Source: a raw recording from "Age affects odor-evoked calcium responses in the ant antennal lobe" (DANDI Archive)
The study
The authors image odour-evoked calcium signals in the antennal lobe of living clonal raider ants (Ooceraea biroi). The collection was made to ask whether odour coding differs between two-week-old, nurse-like ants and two-month-old, forager-like ants, using five general odorants and two alarm pheromones at 3% or 48% in paraffin oil.

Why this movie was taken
It is one of many recordings, not chosen for what it shows. A 61-day-old worker receives 3% ethylpyrazine, a general odorant, triggered from 2.4 to 7.4 s. GCaMP6s (ObirOrco-QF2, 15xQUAS-GCaMP6s; brighter when calcium rises) labels axons of Orco-positive olfactory sensory neurons in the glomeruli. Right antennal lobe, two-photon; up is lateral, right is anterior, though the picture may be rotated or mirrored. Top row: mean of 4 planes 25-70 µm deep; bottom row: mean of 4 planes 85-130 µm deep. Left: fluorescence, with separate contrast for each row. Right: dF/F against the first 3 volumes (dark grey no change, brighter a rise, black a fall). 40 volumes, 1.21 s apart, 0 to 47.18 s; pixels 0.385 µm. Only 8 of 33 planes are used, so some glomeruli are missed. Planes are aligned in x and y only: depth motion can cause flicker or mottling, and bleaching slow dimming.

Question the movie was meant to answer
Does fluorescence in the antennal lobe change around the odour, and if so where, when and for how long?

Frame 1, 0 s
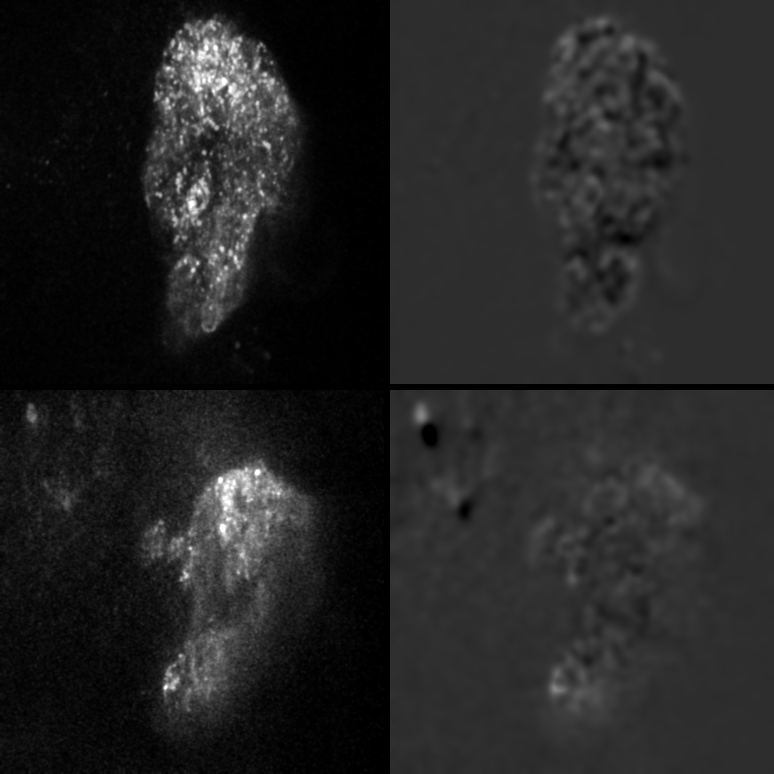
The antennal lobe is the ant's first olfactory relay, and the labelled structures here are the axon terminals of Orco-positive sensory neurons arriving from the antenna. In insects generally, neurons sharing a receptor converge on the same glomerulus, where they drive projection neurons and local interneurons. When an odorant opens the receptor–Orco channels, spikes reach the terminals, calcium enters and GCaMP6s brightens, so an odour should appear as a rise confined to particular glomeruli. The experiment asks which terminals, if any, respond to 3% ethylpyrazine in this forager-aged worker.

Odour delivery has not been triggered, so the lobe is at rest. The terminals already fluoresce, densely speckled in the shallow planes and more diffusely at depth; this reflects indicator amount and packing of axons as well as resting calcium, so bright regions need not be active ones. The dF/F shows fine mixed rises and falls across the shallow lobe, with no glomerulus standing out. A small patch at the medial end of the deep planes is slightly raised, perhaps spontaneous activity, but the paired bright and dark spots outside the lobe indicate that tissue is shifting between volumes, so movement is at least as likely.

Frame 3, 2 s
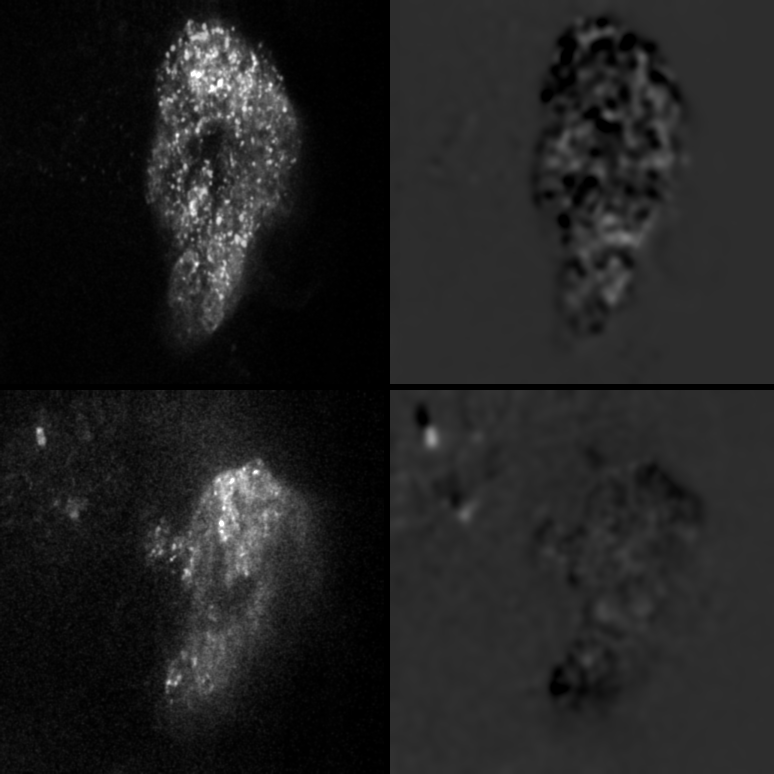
The sensory terminals show no odour response yet. Odour is only being triggered as this volume is taken, leaving almost no time for it to reach the antenna, open receptor channels and raise calcium in the lobe.

What changes is the tissue being sampled. Within this volume the shallow axon puncta thin out and rearrange and the gap in labelled axons widens, while the labelled spots outside the lobe have moved 4 to 8 µm medially, relative to the lobe, since the start. The lobe itself keeps its place because the planes are aligned sideways, so a jump in depth or a deformation is the better reading. The rises and falls in the shallow planes interleave at the scale of puncta rather than filling a glomerulus.

The deep medial patch, slightly raised at first, is now below baseline together with the deep lateral region and the small posterior cluster, which favours movement over the spontaneous activity I considered. All three volumes make up their own baseline, so an early rise must be balanced by a later fall, and this displaced volume lowers the baseline.

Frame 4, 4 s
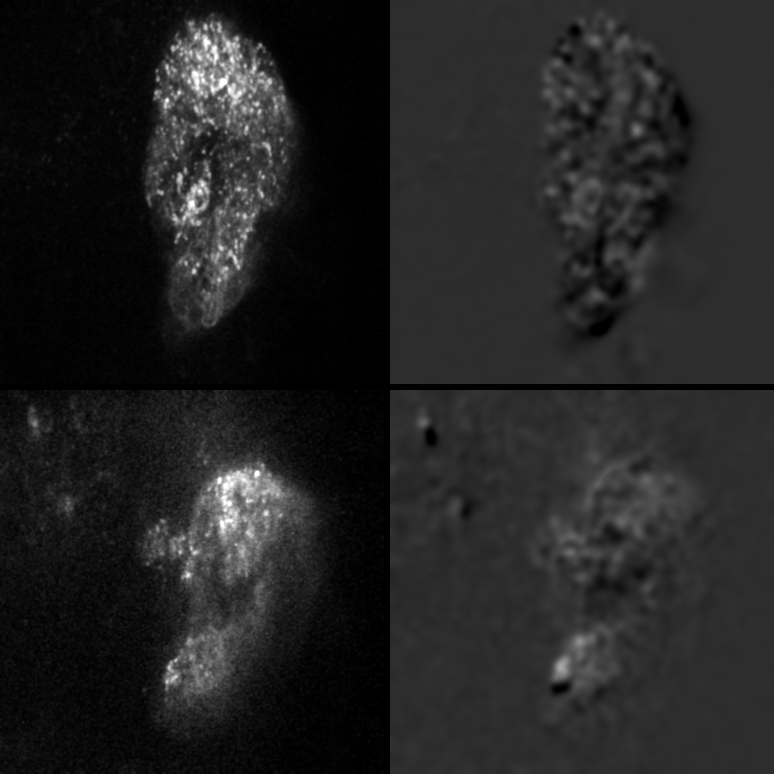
The odour is now on, so receptor neurons could be firing, and the deep terminals have brightened together. The medial glomerular cluster, the lateral region and the small posterior cluster all go from below baseline to roughly 10% above it in one volume. Calcium entering odour-activated terminals could do this, and the timing fits, although three regions rising in step is less selective than one responsive receptor class would be.

Movement is the main rival. The tissue has just rebounded from the jump at 2 s, and all three regions have regained little more than their brightness at 0 s; a third of the baseline comes from that dim, displaced volume. The labelled spots outside the lobe have moved back laterally, reversing their bright–dark pairs, and the strongest rise, a row of puncta along the posterior side of the medial cluster, sits beside a dark medial edge in the same orientation. The shallow lobe also darkens along its anterior and medial borders. There, a ring of labelled axons around one glomerulus is back in view, as at 0 s. Only a rise that persists through the odour while its neighbours stay steady would count as a response.

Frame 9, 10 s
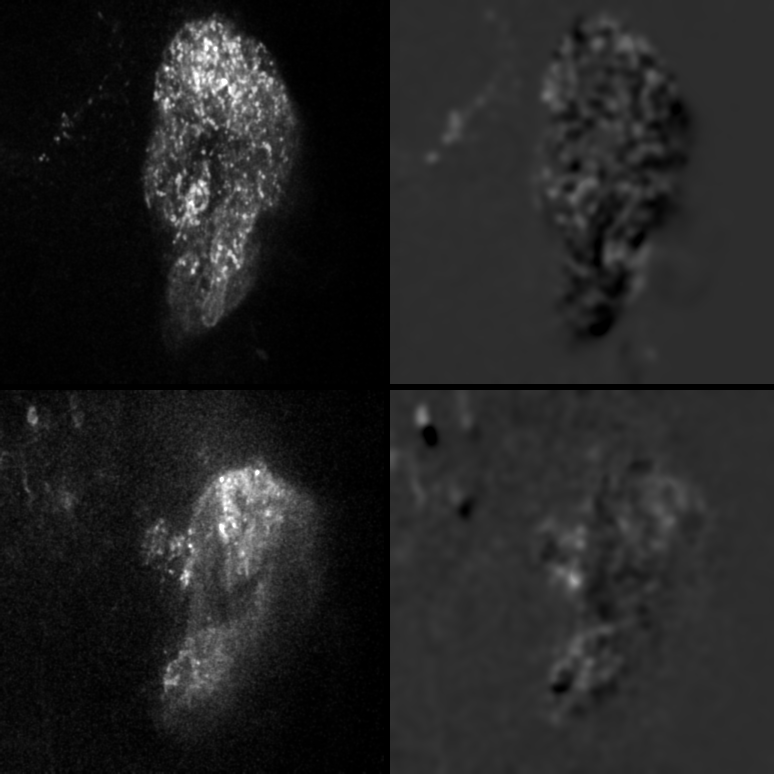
The terminals gave a weak signal that tracked the odour, but displacement tracked it too. In the deep planes the medial, lateral and small posterior clusters stayed roughly 10 to 15% above baseline until 7 s, and a row of puncta along the medial cluster's posterior side climbed from about 35% at 4 s to nearly 60% at 7 s. By 8 s all had fallen to half or less. Calcium entering odour-driven terminals and then being cleared would fit that timing.

Movement fits at least as well. The lateral region's posterior edge and a labelled bead just outside it rose and fell with those puncta, central tissue darkened, and the lobe in both sets of planes sat about 0.3 µm off its baseline position from 5 to 7 s. The fall took one volume, whereas in another ant of this collection one deep glomerulus answering 3-hexanone filled evenly and stayed above half its peak for over 10 s after odour. A second recording of 3% ethylpyrazine in this ant shows no matching rise.

From about 7 to 8 s a thin beaded process behind the shallow lobe and fine fibres in the deep planes came into view and stayed, probably because the focal depth changed. A compact spot where the small posterior cluster meets the main lobe brightens at 10 s and may share that cause. The shallow lobe shows no glomerulus-wide rise. The rise persisted but its neighbours were not steady, so my test is not met and a response remains unproven.

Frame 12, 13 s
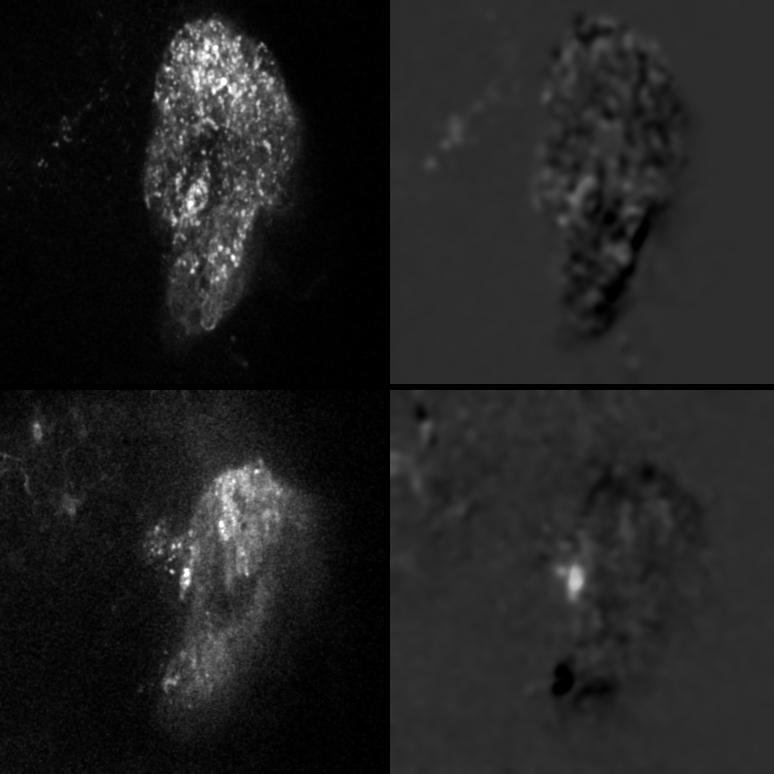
With the odour gone for several seconds, the sensory terminals should be returning to rest, yet the deep medial cluster and lateral region brightened again at about 11 s and lost that rise by 13 s, when the medial cluster's posterior edge fell well below baseline. The same two regions rising without odour weakens the case that their earlier rise was a response to ethylpyrazine.

One compact spot behaves differently: axons where the small posterior cluster meets the main lobe, already brightening at 10 s, passed 70% above baseline by 12 s and stayed bright at 13 s. A delayed or spontaneous calcium rise in a few terminals is possible, but the rest of that cluster faded instead of filling like an active glomerulus. At 13 s fine fibres beyond the cluster also became clearer and the labelled spots outside the lobe jumped medially, while the shallow lobe's anteromedial border darkened. A shift of the tissue, partly in depth, probably explains most of this, and perhaps the bright spot too.

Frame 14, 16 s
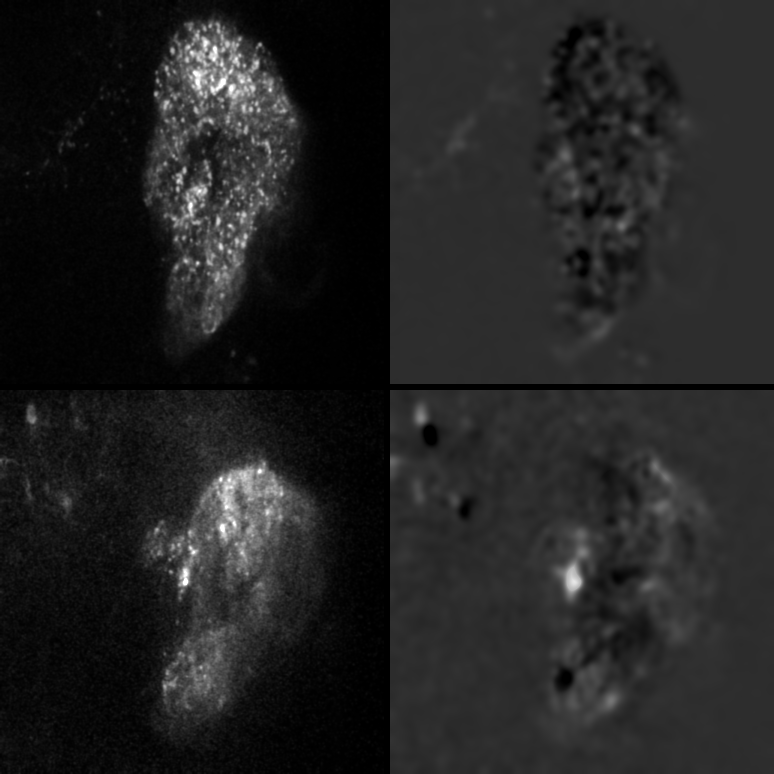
About 8 s after odour ended, the sensory terminals show no new glomerular response, but the compact spot beside the small posterior cluster stays bright, with only a slight rise extending laterally from it. It holds its place while the labelled spots outside the lobe shift laterally and reverse their bright–dark pairs, and it has no matching dark partner. Sideways movement alone therefore does not explain it. Continued calcium entry into a few axons is possible, and since GCaMP6s usually decays within seconds, that would need continuing activity. A lasting depth shift that brought bright axons into the averaged planes would look the same and has more support: in two other recordings of this ant, the same elongated bundle is at least this bright from the first volume, before any odour.

Elsewhere, depth movement is also the better reading. By 16 s the deep medial cluster has a clear rounded outline behind a darker band, and the deep anterior border brightens as a diffuse rim. The shallow lobe's anterior edge recovers while its lateral part darkens, so different terminals are probably being sampled.

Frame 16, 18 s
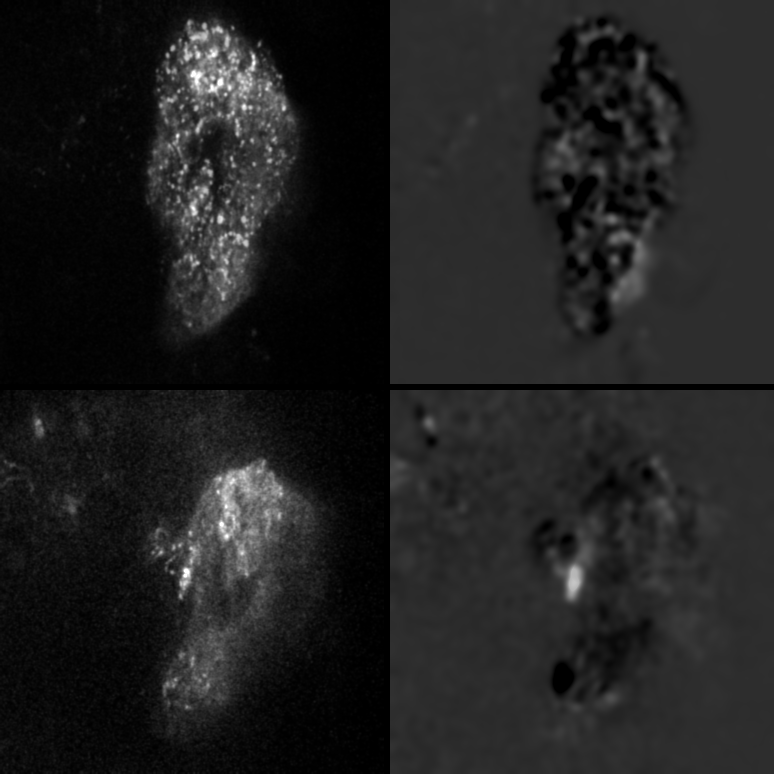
About 11 s after odour ended, the lobe shows an abrupt displacement rather than a glomerular response. The shallow axons change little until 17 s. Within the next volume their puncta become sparser, dark spots scatter across the lobe, and the beaded process behind it almost vanishes. The rearranged shallow axons closely match those at 2 s, before odour could act, so the tissue has returned to a position it held then, probably at another depth. Calcium clearance would not remove thin processes and restore an earlier arrangement in one step. A smooth rise on the anterior flank of the medial end appears in the same volume, where the lobe's outline now bulges outward; newly sampled tissue explains it better than calcium entry.

The deep posterior cluster falls from slightly above baseline to below it, and the labelled spots outside the lobe swing back medially. The compact bright spot beside that cluster survives this jump, though more elongated. Sustained activity in a few axons could do that, but so could a bright bundle lying at this depth, and its late onset still argues against a direct ethylpyrazine response.

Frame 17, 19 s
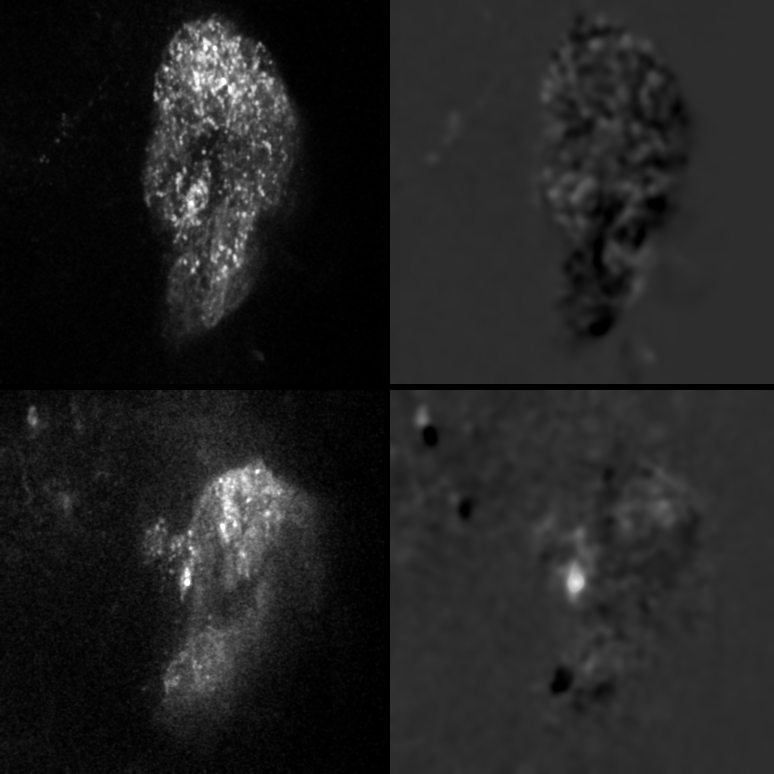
The brain largely rebounds from its jump, so the 18 s changes were mostly displacement rather than terminal activity. Within one volume, the shallow lobe's axonal puncta become dense again, the beaded process behind it reappears, and the smooth rise on the medial end's anterior flank shrinks to a faint strip. GCaMP6s would not normally clear so quickly while thin processes returned at the same time. The return is incomplete: fine lengthwise streaks, probably axon bundles, now show in the medial shallow lobe, which stays below baseline, so its terminals are probably being sampled at yet another depth.

In the deep planes, the posterior cluster recovers to baseline or slightly above as the labelled spots outside the lobe swing back laterally. The compact spot beside it stays bright through both jump and rebound. That would fit sustained calcium in a few axons, but equally a bright bundle that runs through the depths being visited. About 12 s after odour ended, no glomerulus shows a convincing response.

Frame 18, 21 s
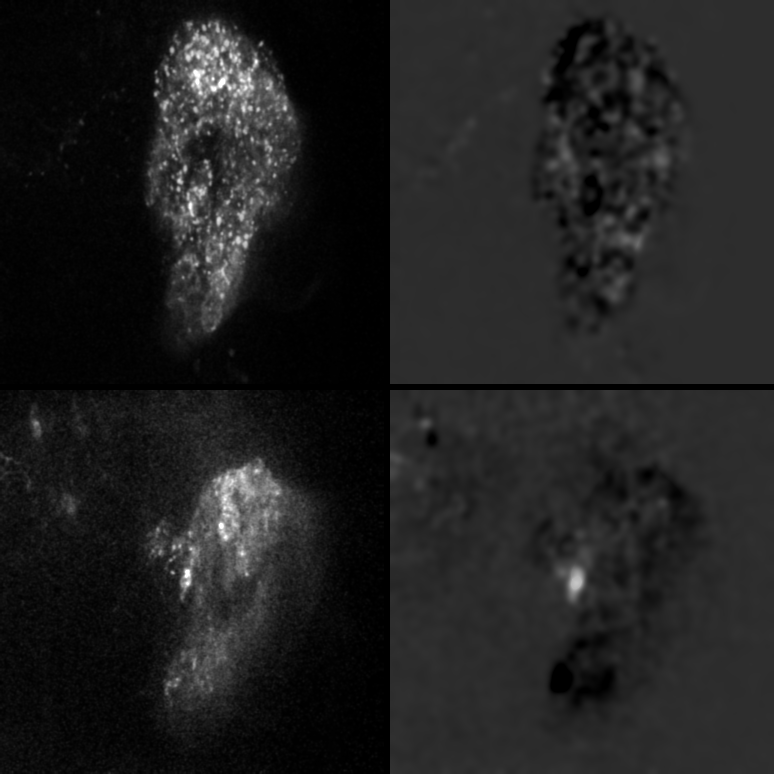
The brain moves again, and the labelled axons show a change of sampled tissue rather than odour coding, about 13 s after odour ended. The shallow arrangement again closely resembles that at 2 and 18 s, so this is another visit to the same displaced position, with milder darkening. In the medial shallow lobe, the lengthwise streaks give way to rounded, rim-like outlines, probably the borders of small glomeruli where axons enter and branch. Patches along its anterior side rise above baseline, while the lateral-posterior border darkens and the beaded process behind the lobe shifts and fades. Activity in one receptor class would not redraw the anatomy like this.

In the deep planes, the lateral region, medial cluster and small posterior cluster all fall below baseline within one volume, as fine fibres appear far behind the lobe and the labelled spots there swing medially. Such broad, simultaneous dimming fits depth movement better than calcium clearance from separate glomeruli. The compact spot beside the posterior cluster remains bright while that cluster dims around it, so sustained calcium in a few axons stays possible, though its onset after the odour still argues against a direct ethylpyrazine response.

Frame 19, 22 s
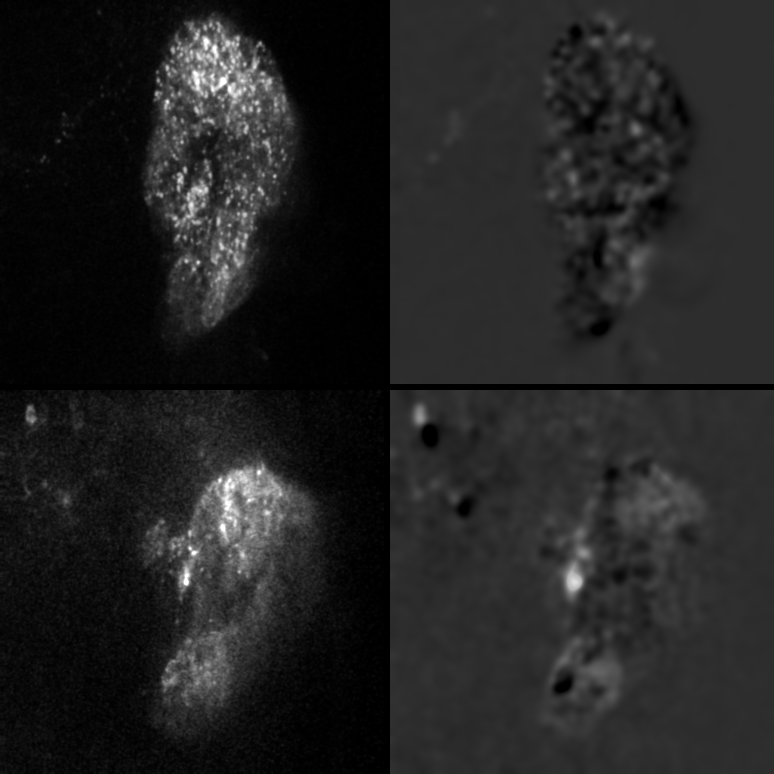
The tissue rebounds, and the deep terminals reverse from broadly dim to patchily bright in one volume, about 14 s after odour ended. The lateral region rises diffusely, and the medial cluster brightens over much of its area, most strongly in its anterior part, around a posterior patch that stays dark as it has since 13 s. Calcium entry could raise a glomerulus like this, but both regions changed sign together as the labelled spots outside the lobe shifted laterally relative to it, with strong bright–dark pairs, so the sensory axons are probably being resampled.

The shallow lobe supports this: a smooth rise and outward bulge return on the anterior flank of its medial end, much as at 18 s, while its tip darkens. A recurring shape suggests the brain revisits similar positions, perhaps as the ant makes repeated muscle or gut movements.

The compact spot stays bright through the reversal, with weaker puncta now trailing laterally along the border of the posterior cluster, perhaps part of one axon bundle. Sustained calcium there remains possible but unproven.

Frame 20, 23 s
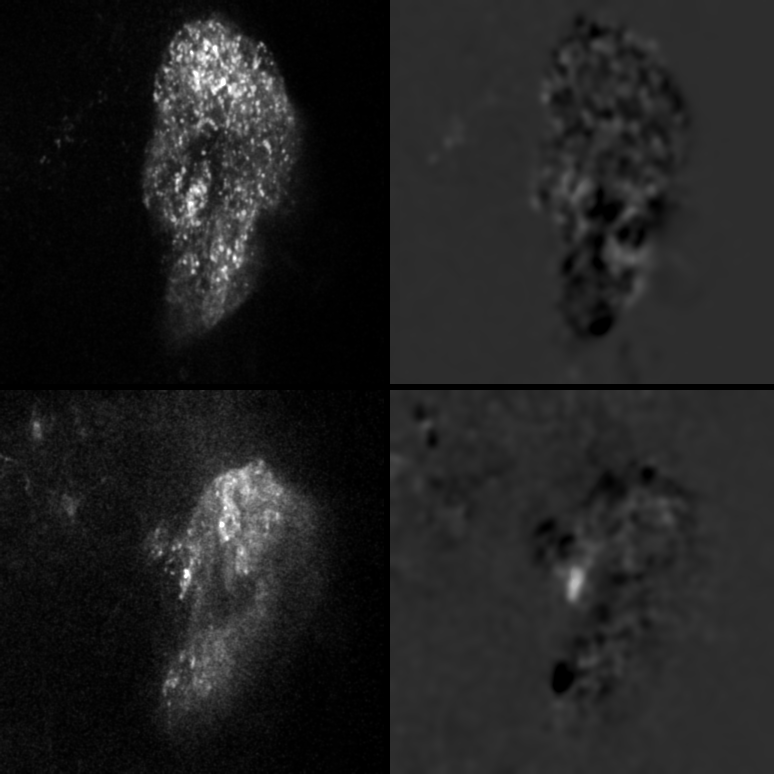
The sensory terminals still show no glomerular response about 16 s after odour ended; the tissue has moved again, and the deep rises seen at 22 s collapse within one volume. The medial cluster loses its rise and rounded outline and becomes mottled around baseline, while the lateral region's smooth rise breaks into faint patches and the small posterior cluster falls below baseline. Separate receptor classes would be unlikely to shut off together this fast, and fine fibres reappear far behind the lobe as the labelled spots there dim and shift, so depth movement is the better reading. In the medial shallow lobe, lengthwise axon streaks give way to coarse puncta, and dark patches open beside a rise that remains on the anterior flank.

The compact spot stays bright, though slightly weaker, but the puncta trailing laterally from it fade with the posterior cluster. That weakens my suggestion that they shared one active bundle; they probably came and went with the imaged depth.

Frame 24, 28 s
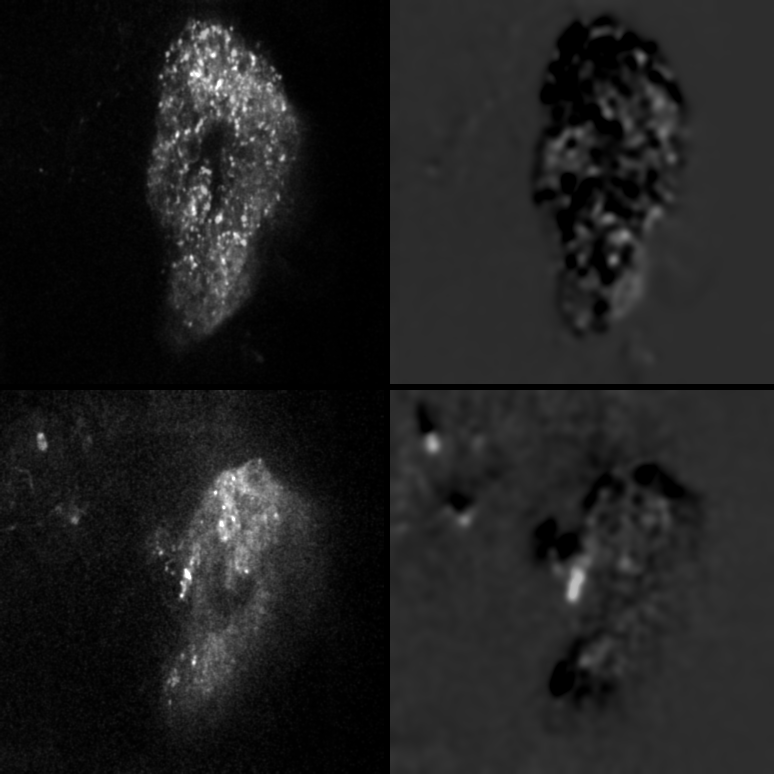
About 20 s after odour ended, the tissue makes another excursion, built up over two volumes, and the sensory terminals show no glomerular response. At 24 to 25 s the labelled spots outside the lobe sit laterally, the small posterior cluster is at or slightly above baseline and the shallow axons look much as before. By 27 s the brightest of those spots has moved about 7 µm medially relative to the lobe, and the posterior cluster has already fallen about 14% below baseline. At 28 s the spots have moved a further 3 µm and their bright–dark pairs have fully reversed. Only in that last volume do the shallow puncta thin out, the central axon-poor gap widen, the beaded process almost disappear and much of the lobe fall below baseline. This closely resembles 2 and 18 s, supporting a return to a similar depth, probably driven by the ant's own movements, rather than a lobe-wide loss of calcium.

The compact spot stays bright throughout, but its shape changes with the displacement: tapered when the outside spots are lateral, elongated when they are medial. Movement therefore shapes the signal, though sustained calcium in a few axons could still contribute.

